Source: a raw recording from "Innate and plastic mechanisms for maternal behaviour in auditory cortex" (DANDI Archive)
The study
Virgin female mice can learn to retrieve isolated pups, which emit ultrasonic distress calls, while co-housed with a mother and litter. The authors imaged calcium in excitatory or inhibitory neurons of female auditory cortex during pure tones, pup calls and tempo-morphed calls, to ask how much call sensitivity is innate and how pup experience and oxytocin shape it.

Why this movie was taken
It is one of many recordings, not chosen for what it shows. NV84 (C57BL/6) is a pup-naive virgin, never co-housed, imaged on three consecutive days as a control for repeated exposure to calls under the microscope; this is day 3. Prototypical calls (most common interval between syllables) were played; the session label appears to list calls 71b, j6a and 61f. Sound times are not stored. One grey panel shows in vivo two-photon imaging of a calcium indicator (type not recorded) in excitatory neurons; brighter means more calcium, which rises with firing. Raw frames 476-709 of 1220, about 0.26 s apart, 0-59.14 s; 3-frame running mean (0.8 s), slight smoothing, fixed contrast, enlarged 1.5-fold. No motion or bleaching correction. Scale not recorded; the view may be rotated or mirrored. Brief events are blurred, and changes cannot be tied to individual sounds.

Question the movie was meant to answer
Do excitatory neurons in a pup-naive female change their calcium signal during a session of prototypical pup calls, and if so which cells, when and how strongly?

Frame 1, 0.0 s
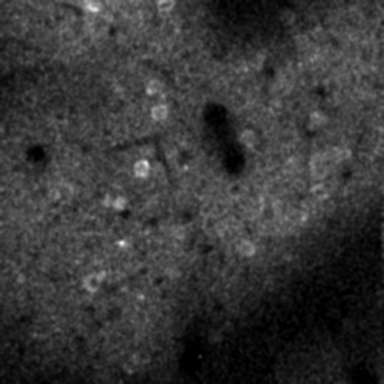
Excitatory neurons of auditory cortex, probably in layer 2/3, lie here in a felt of their own dendrites and axons, the faintly glowing neuropil. When such a cell fires, voltage-gated channels admit calcium, the indicator brightens within a fraction of a second, and pumps and buffers clear the signal over roughly a second or more. Sound reaches these cells through thalamus and neighbouring cortex, while local inhibition, unlabelled here, usually keeps firing sparse. The experiment asks whether pup calls drive cells in a female who has never cared for pups.

At this moment most of the population looks quiet, with only a dozen or so cell bodies standing out from the neuropil. Several are rings with dark centres, as expected when indicator fills cytoplasm but spares the nucleus, which suggests healthy cells. The brightest ring sits beside a thin, forked dark line, probably a capillary; the thick dark bar nearby is likely a larger vessel, since blood carries no indicator. The broad dark flank is probably shadowed by a surface vessel or lies outside the labelled tissue, so activity there would be missed. One frame cannot separate recent firing from high indicator expression; only later changes in brightness can.

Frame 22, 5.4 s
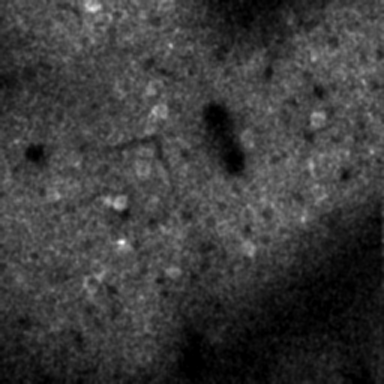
The ring-shaped neuron beside the forked capillary had probably just fired: its signal halves within the first second and then stays low, as expected when pumps and buffers clear calcium after a brief burst. It keeps its shape while the surrounding cells and vessels keep theirs, so loss of focus is unlikely. This answers the earlier doubt: much of its initial brightness was activity rather than high expression.

Other cells brighten at different times. In the touching pair, the dimmer partner flares near 1 s, falls within a second, and flares again more weakly near 4 s, while its neighbour hardly changes; repeated rise and decay in one place points to firing. A faint soma near the dark flank brightens slightly between 1 and 1.5 s, and a cell well beyond the large vessel swells slowly to a peak near 5.1 s. The small spot below the pair fades early, then flares from 4.9 s, perhaps a dendrite or the edge of a cell. Firing is sparse and staggered; only at 5.4 s does the neuropil begin to brighten. Whether calls drove any of this is unknown.

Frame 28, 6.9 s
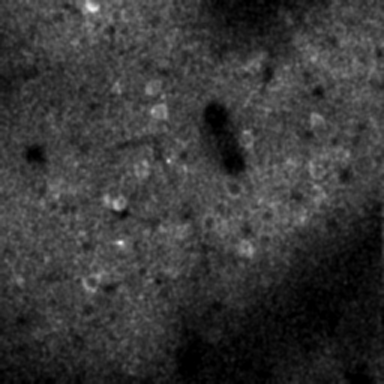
The felt of dendrites and axons brightens together for about a second: between 5.4 and 5.9 s the neuropil rises by several per cent on both sides of the large vessel, then is back by 6.4 s. This could be a brief wave of shared input and firing, as happens when an animal stirs, or a small movement of the brain, because the tissue pattern departs slightly from its usual appearance at the same moment. A beaded process running from the cell above the capillary is visible only then, which either cause could explain.

By 6.9 s the tissue again looks as it usually does, so no lasting change of depth has occurred. That cell now shows a short straight extension, suggesting a pyramidal soma and the base of a dendrite. The small spot sinks by 6.1 s and brightens again by 6.9 s in exactly the same place, without the neuropil, so it is more likely to be refilling with calcium than drifting through focus. The neuron beside the capillary stays dim, and no cell body shows a strong rise.

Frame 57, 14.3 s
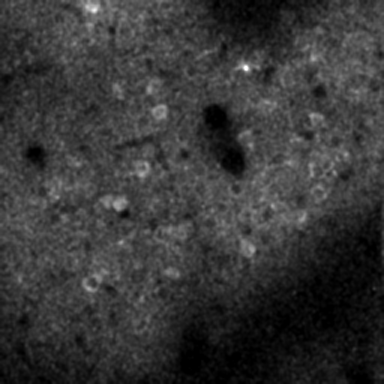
Two excitatory neurons brighten modestly, one after the other. The ring-shaped neuron against the large vessel brightens around its rim at 9.5 s and is dimmer by 10.8 s, about the time a brief calcium load takes to clear. The cell above the capillary then brightens by about a third between 10.5 and 11.5 s and fades by 13 s. Both stay in place while the vessels and neighbours look the same, which favours small bouts of spikes, although each is only a few times larger than the photon noise.

At 14.3 s several fine processes light up together: a compact spot with arms near the large vessel's upper end, absent a moment before, plus a slanting fibre and fainter threads around it. The tissue slips sideways slightly just before, between 13.3 and 13.8 s, so they could have entered focus, but their simultaneous appearance at scattered sites also fits calcium entering the dendrites of one or more cells; their decay should tell. The neuron beside the capillary shows a slightly clearer ring at 14.3 s, perhaps a weak rise. The earlier small spot has faded, and strong firing remains absent.

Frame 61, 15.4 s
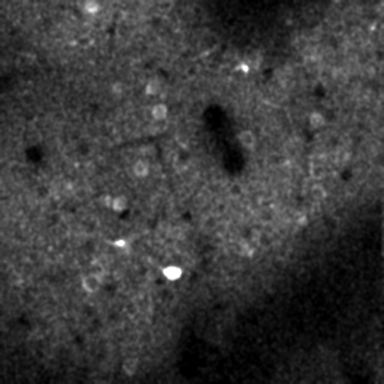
An excitatory neuron below the touching pair, toward the dark flank, fires strongly here, the clearest calcium event so far. Its barely visible soma becomes a bright ring by 14.6 s, its rim exceeds the display range by 14.8 s and the whole soma by 15.1 s, so its peak cannot be read. The ring fits calcium-bound indicator in the cytoplasm around a dark nucleus. Vessels and nearby cells hardly change, so firing is the best explanation. The steep rise probably reflects a spike burst, blurred by averaging.

The scattered processes near the large vessel's upper end peak together at about 14.8 s and are already fading at 15.4 s. A shared rise and fall suggests calcium in the neurites of an active cell lying mostly outside this plane, just before the flank soma peaks.

The small spot below the pair follows, faint until 15.1 s and intense with thin arms at 15.4 s. This recurrence to far greater brightness, in the same place, makes activity likely; it may be a small soma or a dendrite. Their order does not show that one drives the other. Any link to calls remains unknown.

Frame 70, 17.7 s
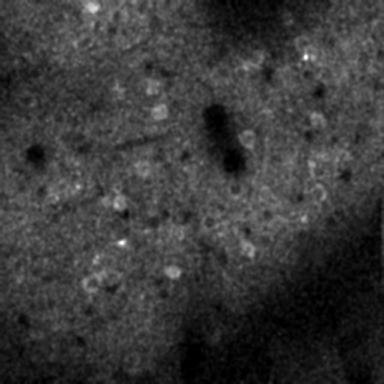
The strongly active neuron below the touching pair is recovering from its burst: calcium extrusion and buffering now outpace entry, and the indicator releases its bound calcium. Its soma still exceeds the display range at 15.9 s, shrinks to a less saturated core by 16.4 s, and is a modest disc by 17.7 s, still clearer than before it fired. The surrounding tissue keeps its appearance throughout, so loss of focus is not needed to explain the fall. A rise of under a second and a decay of about two fit one burst without sustained firing, though clipping hides the early decay.

The small spot peaks later, near 15.9 s, and fades less, so the two do not share one time course. The spot near the large vessel's upper end sinks smoothly, to about a third of its rise by 16.9 s and almost to nothing by 17.7 s. A decay of about three seconds is what clearing calcium looks like, and it makes activity in those processes likelier than a passing change of focus. A bright point appears beyond that vessel at about 17.2 s, perhaps another active neurite.

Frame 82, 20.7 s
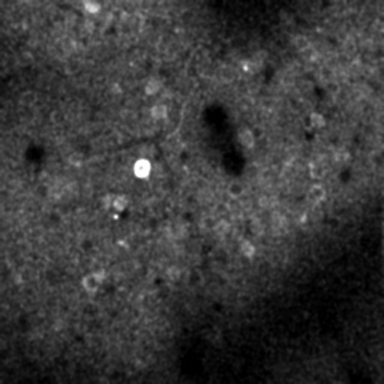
The neuron beside the forked capillary, mostly dim since its opening fall, fires in two bouts, the second much larger. Its soma becomes a bright ring by 18.2 s, stays raised with a small second bump through 20.2 s, then climbs within half a second until nearly the whole soma exceeds the display range at 20.7 s. The touching pair and the tissue around it change little, making bursts of spikes much the best explanation. Calcium left from the first bout probably adds slightly to the second.

As the second bout rises, a thin, winding process appears near the capillary's fork, running away from the soma's side. Its timing suggests that it is this neuron's own dendrite or axon filling with calcium, although the gap to the soma is not traced. A bright point beneath the touching pair appears at the same moment, and the spot near the large vessel's upper end brightens again from 20.0 s; neither can be assigned to a cell. The previously active neuron below the pair sinks almost into the neuropil, completing its recovery. Strong firing thus shifts between individual cells; its link to calls remains unknown.

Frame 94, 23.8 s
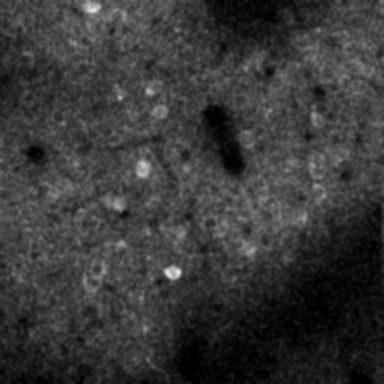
The neuron beside the forked capillary reaches its peak and then clears its calcium, while another excitatory neuron near the dark flank fires. In the first cell the whole soma exceeds the display range by 21.0 s, and the saturated area is shrinking by 21.8 s, hiding the true peak. A dark centre returns by 22.8 s, and by 23.8 s only a modest signal remains. The tissue slips slightly sideways near 22 to 22.5 s but keeps its cells and vessels, so extrusion and buffering explain the fall better than lost focus.

The winding process fades between 21.2 and 21.8 s, while the soma is still saturated. Thin neurites have little volume for their surface and usually clear calcium faster than a soma, so this order is compatible with its belonging to the neuron. The point beneath the touching pair has also nearly gone by 21.8 s.

The second neuron is a faint disc at 23.3 s and a bright ring by 23.8 s, a rise in place that favours a spike burst. Its position is that of the cell that fired near 15 s, firing again.

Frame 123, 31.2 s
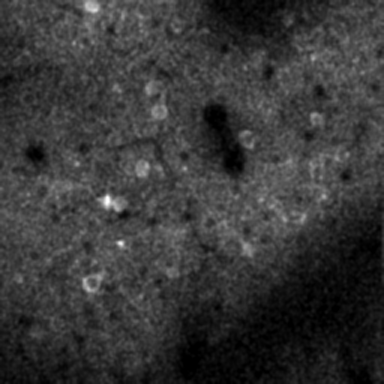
Excitatory neurons keep firing in separate bouts. The cell near the dark flank peaks at about 24.3 s, saturating briefly, and then clears its calcium over about six seconds, nearly merging with background by 31.2 s. That is slower than its recovery near 15 s, and a small rebound at 25.6 s suggests that a few further spikes kept calcium entering. The neuron beside the forked capillary sinks by 27.6 s, then forms a bright ring at 28.7 s and fades by 30.0 s, a third burst, smaller than the last and without any visible winding process.

The small spot below the pair fires on its own schedule: it brightens at 26.4 s, holds a plateau to about 28 s, falls by 30.0 s and flickers up again near 30.7 s, while neither large soma rises with it at 26.4 s.

At 31.0 s the dimmer member of the touching pair abruptly develops an intense core with thin arms, while its partner barely changes and the vessels look the same. This favours activity in that cell or in a neurite crossing it. The lower ring cell also brightens modestly. Any link to calls remains unknown.

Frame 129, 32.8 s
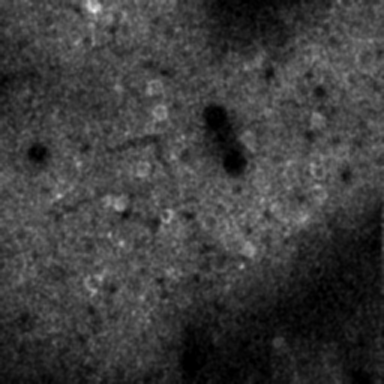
The dimmer cell of the touching pair clears the calcium from its flare. Its core is still at full brightness at 31.5 s, falls to about half its rise by 31.7 s, and sinks to background by 32.8 s. It ends where it began, with its partner and the vessels unchanged, so this is a brief in-place transient and firing of that cell, or of a neurite crossing it, remains the best reading. The small spot below the pair dims by 31.5 s and stays faint. The neuron beside the forked capillary loses the rest of its earlier signal, fading to a faint ring.

From about 32.5 s the neuropil brightens across the tissue, most strongly on the side of the dark flank, and a small ring across from the pair emerges, faint at 32.5 s and clear at 32.8 s. The tissue slips slightly sideways at this time, so a small movement may contribute, but shared input reaching many processes would look much the same. Whether the small ring decays in place will help to decide whether it fired.

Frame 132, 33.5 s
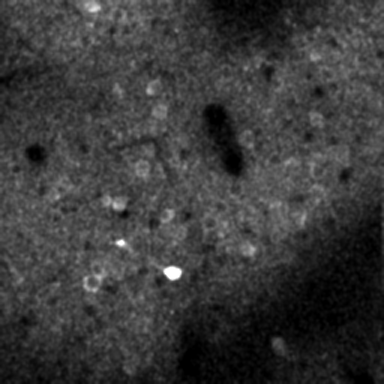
The excitatory neuron near the dark flank, apparently the one active around 15 and 24 s, fires another strong burst. Its soma, barely distinct from the neuropil at 32.8 s, is a bright ring by 33.0 s and exceeds the display range across its whole area by 33.5 s, far too large a rise in one place for refocusing.

This burst begins during a shared brightening. The neuropil peaks at 33.0 s, up by nearly a tenth around the touching pair and by about half that beyond the large vessel, and is already falling at 33.5 s. The small ring across from the pair peaks at 33.0 to 33.3 s and the lower ring cell brightens slightly. A common input or a shift in arousal could produce this pattern; a small tissue movement could add to it.

A thin process, probably a dendrite, now extends from the active soma toward the small spot, which flares at 33.5 s with an arm pointing back. The alignment, and the spot's similar delay near 15 s, suggest that it is part of this neuron's dendrite, although the gap between them is not traced and their decays differed earlier.

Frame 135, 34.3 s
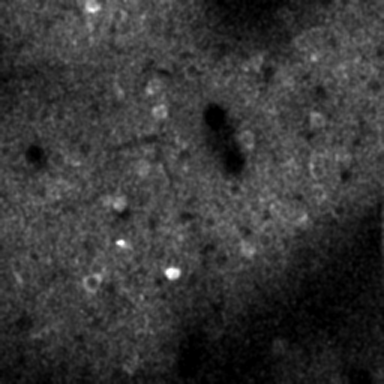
The burst-firing neuron near the dark flank passes its calcium peak and starts to clear. Its soma is still saturated at 33.8 s, the saturated area shrinks through 34.1 s, and by 34.3 s only a small part exceeds the display range, so extrusion and buffering now overtake entry, with no sign of a second burst. The neuropil is back at its usual level by 33.8 s, so the shared brightening was much shorter than this soma's transient.

The process reaching from the active soma fades by 34.3 s; a thin dendrite can empty of calcium faster than a soma, or may have slipped out of focus. The small spot stays intense, a real calcium rise, but its link to this soma remains untraced. The small ring across from the pair fades smoothly in place over about a second. Together with its fast rise, that decay is compatible with a brief firing of a small cell, though a short excursion in depth during the shared brightening could look similar. The neuron beside the capillary stays dim, and no other soma clearly joins in.

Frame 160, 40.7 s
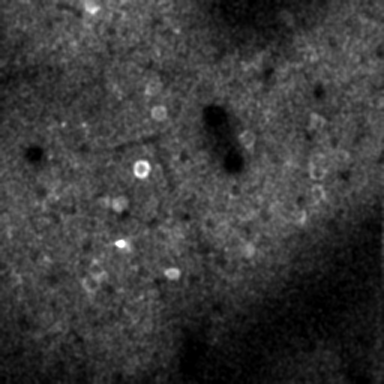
Three active structures fire again at staggered times. The neuron beside the forked capillary becomes a bright ring by 35.3 s, peaks at 35.8 s with most of the soma saturated, and clears over about three seconds; it is dim at 40.4 s and then brightens sharply again by 40.7 s. Neighbouring cells and vessels look the same before and after, so new spike bursts explain this. The brighter member of the touching pair also rises slightly near 35.8 s. The neuron near the dark flank has cleared its earlier calcium by about 37 s, fires again from 39.4 s, peaks near 40 s and is fading at 40.7 s.

The small spot stays intense until 37.4 s in several bumps, one at 35.3 s and a larger one near 36.9 s, while the flank soma fades. It is faint at 39.9 s when that soma is near its peak, and flares at 40.4 to 40.7 s. Spikes spread back into dendrites within milliseconds, and distal calcium events without a somatic one are rare in cortical pyramidal cells (PMC6974354), so this mismatch weakens my suggestion that it belongs to that neuron; another cell is likelier. Any link to calls remains unknown.

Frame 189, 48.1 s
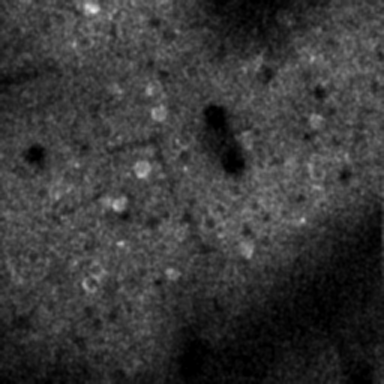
The neuron beside the forked capillary completes its largest burst so far and then clears its calcium. The whole soma exceeds the display range by 41.0 s and stays saturated for nearly two seconds, suggesting prolonged firing; the saturated area shrinks from 43 s, the soma is a modest disc by 44.5 s and fades slowly through 48.1 s. The slow tail, with a slight bump at 46.1 s, could be residual calcium or occasional further spikes.

The thin winding process near the capillary's fork lights up again, clearest at 41.0 to 41.5 s, along the path it took at 20.7 s, and a short stub appears on the soma. Its return at the onset of this cell's other large burst makes it very probably one of the neuron's own neurites.

The neuron near the dark flank is faint at 42.0 and 43.3 s, brightens at 44.5 s and fades by 46.9 s, probably a smaller bout. The small spot stays high until 43.5 s, falls by 44.5 s and flares again near 46.1 s, after the flank soma rather than with it. The small ring across from the pair also brightens near 43.3 s and fades within a second, in the place where it appeared at 33.0 s. Any link to calls remains unknown.

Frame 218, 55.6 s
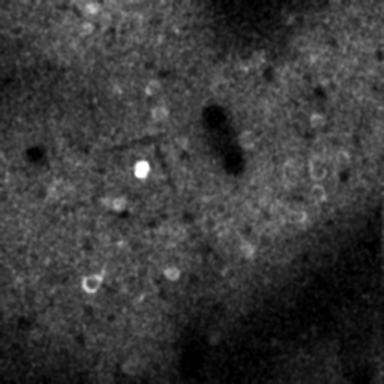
The neuron beside the forked capillary finishes clearing its earlier calcium, rests as a faint ring from about 50 s, then fires another strong burst. It starts to rise at 53.2 s and exceeds the display range across its whole area by 53.8 s, a rapid train of spikes. By 55.6 s the bright area has shrunk slightly, so clearance is beginning. For the third time the winding process near the capillary's fork lights up as a large burst begins, from 53.5 to 54.0 s, while it was not clearly seen with the smaller bouts near 28.7 and 35.8 s. That fits a neurite of this neuron that only strong firing fills with calcium; in layer 5 cells, small somatic events often fade before reaching the distal dendrite (PMC6974354).

A few other structures brighten. The spot near the large vessel's upper end flares briefly at about 54 s, and the flank neuron shows two small rises, at 53.5 and 55.5 s. The lower ring neuron doubles its rim signal between 55.0 and 55.8 s and shows a short process, probably a dendrite, which looks like a brief bout of its own. The small spot stays faint throughout, so its shared fall with the capillary-side neuron near 44 s was probably coincidence.

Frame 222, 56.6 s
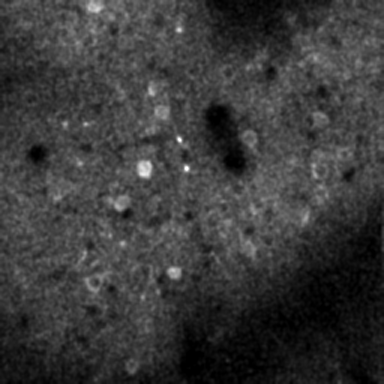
The neuron beside the forked capillary is clearing the calcium from its latest burst. Its soma loses saturation at the centre by 55.8 s, while the vessel's side branch is still faintly visible, and is a bright but unclipped disc by 56.6 s. Extrusion and buffering therefore probably start the fall. The branch has gone by 56.3 s, so lost focus may add to the later dimming.

That depth shift probably explains most other changes. The lower ring neuron dims, its short process gives way to fine neurites nearby, and the cell against the large vessel becomes a clear ring. Two compact points between the capillary and that vessel emerge at 56.1 s and are intense by 56.3 s, with weaker points elsewhere. They are probably dendrites crossing the new plane; their intensity could also reflect calcium, but no parent cell can be traced. The flank neuron changes little and the small spot stays faint, so no second soma clearly fires.

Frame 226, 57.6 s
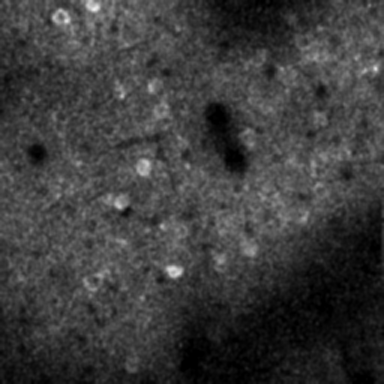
The neuron beside the forked capillary keeps clearing its calcium. Its soma dims steadily to a moderate ring-like disc by 57.6 s, even as the capillary's side branch partly returns, so extrusion and buffering explain the fall better than lost focus.

Meanwhile several other cells brighten in quick succession while the tissue is still displaced from its earlier position. The flank neuron brightens by 56.8 s, forms a strong ring at 57.1 to 57.3 s and begins to dim by 57.6 s, probably a bout of spikes. The next cell along the dark flank, invisible until 56.3 s, emerges as a faint shape. A ring-shaped cell at the far edge of the tissue, well beyond the capillary, appears at 57.3 s and is bright by 57.6 s; the vessels change little in that step, which hints at firing, but later decay in place is needed to confirm it. The neuropil is raised by several per cent over the same period. Movement of the animal, with the arousal that often accompanies it, could raise firing broadly as well as shift the tissue.

The two compact points fade within half a second, one leaving a thin thread, which favours processes crossing the focal plane. The small spot stays faint.

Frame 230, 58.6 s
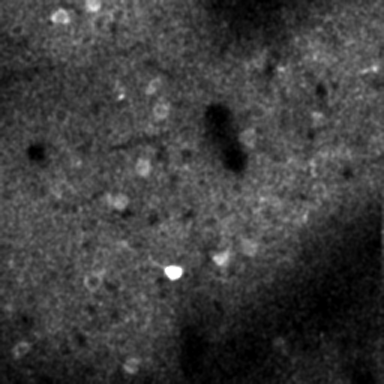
The flank neuron fires a second, much larger burst before clearing the calcium from its smaller bout. Its ring dims slightly through 58.1 s, brightens steeply by 58.4 s and exceeds the display range across the whole soma by 58.6 s, hiding the peak. A rise this large in one place needs spikes. A thin process, probably a dendrite, reappears toward the small spot, which stays faint, so their link remains doubtful.

This burst falls within the strongest shared brightening of the minute. The neuropil around the touching pair rises by about 12% at 57.9 to 58.1 s, and the tissue beyond the large vessel brightens too, before both subside by 58.6 s. The tissue is displaced and partly changed in depth during this period, with a new ring at its lower edge by 58.4 s, so true activity and movement cannot be fully separated; arousal could cause both.

The next cell along the dark flank grows into a bright wedge with a short extension. It could be firing, or be a pyramidal soma entering focus. The far-edge ring cell stays at its peak from 57.9 to 58.4 s, then drops by a third at 58.6 s as it changes shape. The neuron beside the capillary keeps dimming.

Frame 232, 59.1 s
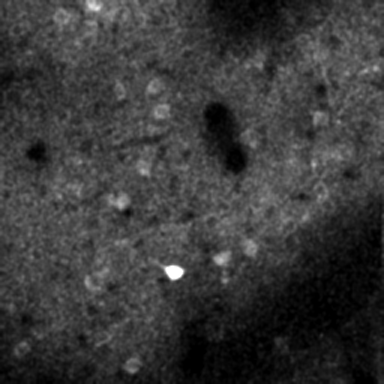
The flank neuron holds a high calcium load from its latest burst: its soma still exceeds the display range at 59.1 s, with the saturated area largest near 58.9 s and little changed since. The base of the probable dendrite remains visible. Spikes may still be adding calcium, or clearance may be hidden by clipping. The small spot stays faint, again giving no support for a link to this soma.

The tissue remains displaced. The lower ring neuron opens into an arc, a bright point above the capillary gives way to a small ring, and fine neurites appear near the tissue's lower edge. The neighbouring wedge cell dims and loses its extension as beads appear below it, so its firing remains unconfirmed. The far-edge ring fades in place, as clearing calcium would, but the shift could do the same.

Across this stretch, two excitatory neurons in a pup-naive female fire repeated strong bursts at mostly separate times. Three brief, shared rises of the neuropil, near 6, 33 and 58 s, stand out from this sparse firing, the last two together with bursts of the flank cell. Without sound times, these could be call responses, movement-related or spontaneous activity.

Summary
Excitatory neurons of auditory cortex admit calcium when they spike, and then pumps and buffers clear it over seconds. Two of them dominate this minute. The neuron beside the forked capillary starts bright and falls within a second, then fires near 18–21, 28.7, 35–36, 41–43 and 53.5–55.6 s. The neuron near the dark flank, barely visible at 0 s, fires strongly near 15, 24, 33.5, 40 and 58.6 s, with smaller probable bouts near 44.5 and 57 s; it still exceeds the display range at 59.1 s. Rises take about a second or less, clearance roughly two to six. A winding process lights up with the capillary-side cell's three largest bursts and is very probably its neurite. Smaller structures flare separately: the dimmer cell of the touching pair near 1, 4 and 31 s, the small spot repeatedly, and fine processes near the large vessel at 14.8 s. The neuropil rises briefly and together near 6, 33 and 58 s. The tissue holds its position well until about 56 s, apart from small slips, then shifts; late weak changes are therefore uncertain.

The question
Yes, some excitatory neurons in this pup-naive female change their calcium signal during the session, but the movie answers only partly. Which cells and when are clear for two neurons: the capillary-side cell (faint at 53.0 s, saturated at 53.8 s) and the flank cell (saturated at 15.1, 33.5 and 58.6–59.1 s). How strongly is known only as a lower limit, because the largest peaks exceed the display range. Without sound times, none can be called a response to pup calls. A recording of the same field in this mouse on day 1, with tempo-morphed calls, shows the flank neuron bursting again while the capillary-side cell stays quiet and two other cells fire strongly, so which cells dominate differs between these recordings; day, sounds and slight differences in depth cannot be separated, nor innate sensitivity from repeated exposure.

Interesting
First, the small spot below the touching pair flares near 5, 15, 26.5, 33.5–37, 41 and 46 s but follows neither bursting soma consistently. It may be a dendrite of an unseen cell, or a small soma. I am fairly sure of calcium activity, since it always returns to the same place, but unsure of its source. A volume scan and correlation over all 1220 frames could identify its parent.

Second, the winding process appears at 20.7, 41 and 53.8 s with the capillary-side cell's largest bursts, but is not clearly seen with its smaller ones. In layer 5 cells of visual cortex about 40% of somatic events fade before the distal tuft (PMC6974354); a similar loss, or merely too little light, could explain it. Faster imaging of soma and process together, without clipping, would decide.

Third, the shared neuropil rises near 33 and 58 s coincide with flank-cell bursts and small tissue displacements. Movement or arousal might drive them: spontaneous whisker twitches are accompanied by activity in some excitatory cells of auditory cortex, and sounds can trigger similar twitches (PMC13326863), while arousal can depolarise this area (PMC5883328). A depth change or coincidence could also explain it. The flank cell's first three bursts fall about nine seconds apart, but its later bursts here and its bursts on day 1 are irregular, so a rhythm is unlikely. Sound times, pupil or face video and a calcium-independent label would separate calls, arousal and focus.

